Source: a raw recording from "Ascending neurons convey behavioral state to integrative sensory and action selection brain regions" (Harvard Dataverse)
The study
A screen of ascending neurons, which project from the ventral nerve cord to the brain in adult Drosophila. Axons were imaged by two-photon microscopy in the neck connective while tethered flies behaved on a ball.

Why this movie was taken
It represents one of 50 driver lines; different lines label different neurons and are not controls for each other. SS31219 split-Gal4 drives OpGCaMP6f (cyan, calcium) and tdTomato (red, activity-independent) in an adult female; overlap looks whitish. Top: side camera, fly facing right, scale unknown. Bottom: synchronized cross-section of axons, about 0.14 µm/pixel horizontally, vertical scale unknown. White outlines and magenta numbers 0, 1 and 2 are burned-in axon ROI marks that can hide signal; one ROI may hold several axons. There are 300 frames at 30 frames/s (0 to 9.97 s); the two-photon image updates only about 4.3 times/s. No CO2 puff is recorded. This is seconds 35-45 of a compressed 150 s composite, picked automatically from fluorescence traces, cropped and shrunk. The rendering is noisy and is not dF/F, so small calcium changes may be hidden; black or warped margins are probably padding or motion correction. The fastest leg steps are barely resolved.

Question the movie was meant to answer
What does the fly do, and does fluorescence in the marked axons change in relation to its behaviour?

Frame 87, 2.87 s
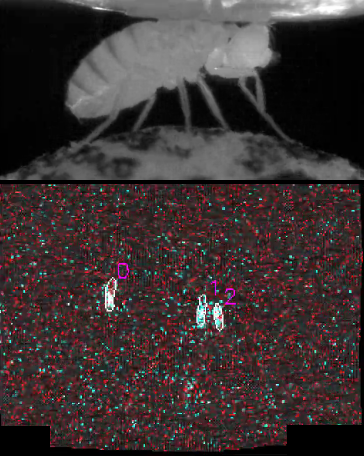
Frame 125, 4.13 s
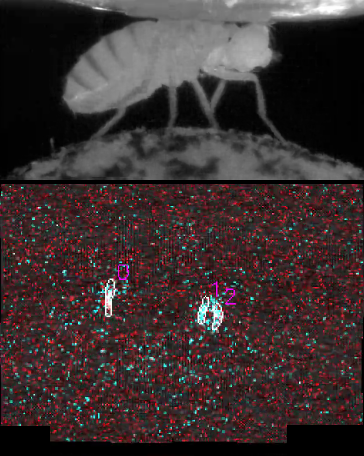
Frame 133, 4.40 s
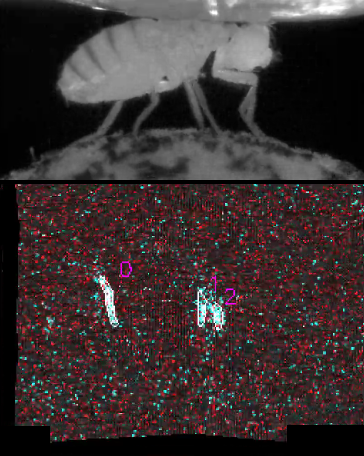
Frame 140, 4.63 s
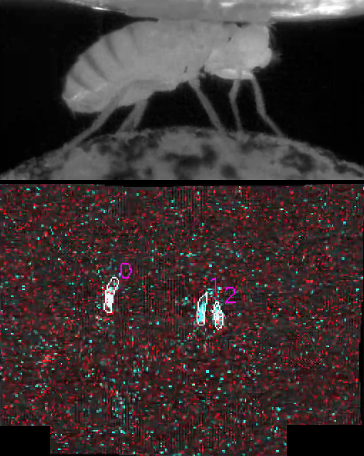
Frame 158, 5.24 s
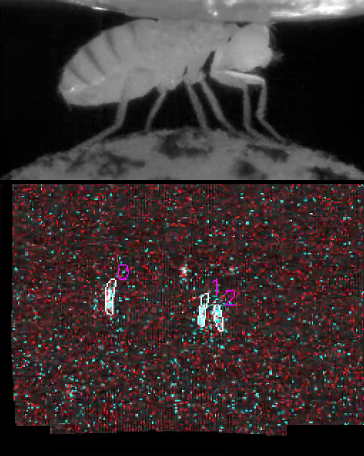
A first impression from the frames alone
Delayed, shared and sustained OpGCaMP6f rise during the second walking period only. Frames show all three regions richer in OpGCaMP6f from about 2.5 to 3.2 s onward while tdTomato stays similar; the level mostly persists through short pauses. It lags brisk walking (about 2.0 s) and did not follow the slower opening bout. Inference: these neurons may report walking vigour or a persistent arousal or postural state. A less obvious option is slow integration of recent events, including the preceding proboscis extensions or halt. Indicator decay alone could bridge the short pauses.

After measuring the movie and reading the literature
Neck axons brighten after walking resumes
In one fly, nerve fibres carrying signals from body to brain brightened once and stayed bright, about 0.7 to 1 second after walking resumed and just as the abdomen lifted, but a single event in a clip chosen from the fluorescence traces cannot show whether they report walking, posture or something else.

First, the limits. This is one step in one fly, in a 10 s window picked from fluorescence traces, so a large change was likely to be included. No same-line replicate, full trace or calcium-insensitive green control could be examined.

Within those limits the observation holds. The fly walks, halts while extending its proboscis, then resumes: leg motion is strong by 1.80 s and the ball rolls forward steadily from 2.03 s. The axons stay dim through all of this, then brighten in the image shown from 2.77 s in regions 1 and 2 (2.53 s in region 0) and stay brighter. Green minus red rose in 3 of 3 regions; red and 12 of 12 background boxes did not. After the step, 31 of 31 images in region 1, 28 of 31 in region 2 and only 13 of 31 in region 0 exceed every earlier image.

Two descriptions need narrowing. The opening walk had weaker leg motion but not slower ball travel. Persistence through pauses is untested: the only later still-ball period lasts 0.2 s.

Neither of the two walking periods shows a rise at its start. The authors' indicator rise of 0.14 s does not explain a 0.7-1.0 s delay, and the same measurement finds a prompt rise in 2 of 2 regions of another line, SS42740. Forward speed fits poorly, and after the step no speed or leg measure predicts the signal.

The abdomen starts to lift as the signal steps up. I therefore tested posture. At 3 later lifts region 1 rose at only 1, and the combined signal at 2 (p 0.14). The clearest, at 5.8 s, coincides with a large image shift. Correlation within the bright period is weak (r 0.37, p 0.07), unclipped abdomen height fits no better than delayed walking, and an earlier abdomen drop did not lower region 1. The screen also left out neurons with major abdominal-ganglion innervation. Posture remains possible, not supported.

The nearest opened paper is the source, PMC10076225, which reports that most of its ascending neurons encode walking or rest. It probably plots this trace, but its figures could not be seen. What is left as new is small: a delayed step in this line at one walking period.

My reading: a real calcium step, probably a broad locomotor-state signal (about 55%), with posture at about 15%. What it encodes and why it is delayed are not shown. More SS31219 flies, with lifts and walking occurring separately, would decide.

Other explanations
1. Abdomen elevation or whole-body posture (about 17%). For: abdomen first stays >2 px raised from 2.77 s, the same time as the step; clipped height gives r2 0.76 with no extra lag (clip chosen after seeing the data); the largest lift (5.8 s) coincides with higher signal in 3 of 3 regions. Against: of 3 further lifts tested, ROI 1 rose at 1 of 3, ROI 0 at 1 of 3, ROI 2 at 2 of 3, combined 2 of 3, p 0.14; within-period correlation combined r 0.37, p 0.07, single regions p 0.17-0.52; unclipped height (0.67) fits no better than delayed walking (0.71-0.75); the abdomen drop at about 1.0-1.7 s brings no fall in ROI 1 (19.6 vs 14.5; 3 images). Forelegs also change posture. The 5.8 s lift coincides with the largest image-registration shift, so that coincidence may be motion. The screen left out neurons with major abdominal-ganglion innervation.
2. Leg vigour with slow integration (about 12%). For: 1 s kernel, 0.43 s lag, r2 0.54. Against: leg motion already 11.9 in the dim early second bout, no positive correlation after the step.
3. Arousal or another unmeasured state, turning, or delayed effect of the halt or proboscis extensions (about 11% together). Turning was not measured; one event each, neither supported nor excluded.
4. Motion, focus or display artefact (about 5%). Against: red flat, 12 of 12 background boxes flat, largest early registration shift at 1.37 s not 2.77 s. Outlines of ROI 0 grow (67 to 86 px; ROIs 1, 2: 37 to 41, 30 to 33), so ROI 0's small rise is the least secure.

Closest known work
Nearest, PMC10076225 (source, opened in parts): same lines, preparation and indicator; ascending neurons encode walking, rest, turning, foreleg actions and proboscis extension; walk ANs (SS29579) follow walking onset well, PE-ANs ramp over seconds. Left as new: only a delayed step in SS31219 at one walking period, coincident with an abdomen lift, not found in the passages read.
PMC6197219 (opened by keyword): two-photon imaging of VNC and connective in behaving flies; other cell types, abdomen glued to the stage.
PMC10168698 (opened by keyword): brain activity rises with walking, mostly bottom-up, some components before walk onset; brain regions, not connective axons.
PMC10274802 (abstract only, not opened): ascending flight-motor-state circuit.
No paper on abdomen-posture coding by adult fly ascending neurons was found in a limited search.

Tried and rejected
- Background or contrast drift: 12 of 12 control boxes flat.
- Focus: red flat.
- Noise: shuffles never reach the step size.
- Forward speed with indicator kernels: poor fit.
- Persistence through pauses: only 0.2 s of still ball.
- Graded abdomen coding: p 0.07 combined, single regions not significant; 3 further lifts, p 0.14.
Needed tests that could not be run: other SS31219 flies, the full 150 s or longer trace, raw dF/F, a calcium-insensitive green control, turning velocity, abdomen lifts without walking, rests of several seconds.
Excerpting and projection: the window was chosen automatically from fluorescence traces, so containing a large change is expected by selection and its coincidence with behaviour may be favoured by chance; p values do not correct for this. History before 0 s is unseen. Rendering saturates and compresses amplitude. The 0.23 s image hold limits timing. No averaging or projection of the raw data is stated in the record, and the flat red argues against these making the step.
My errors: circular-shift p values in a check (all 0.04) were invalid (missing values) and are replaced by; the first abdomen tracker failed on other movies, so its correlations are unused; the dorsal-outline tracker agrees with it in the main movie (r 0.97).

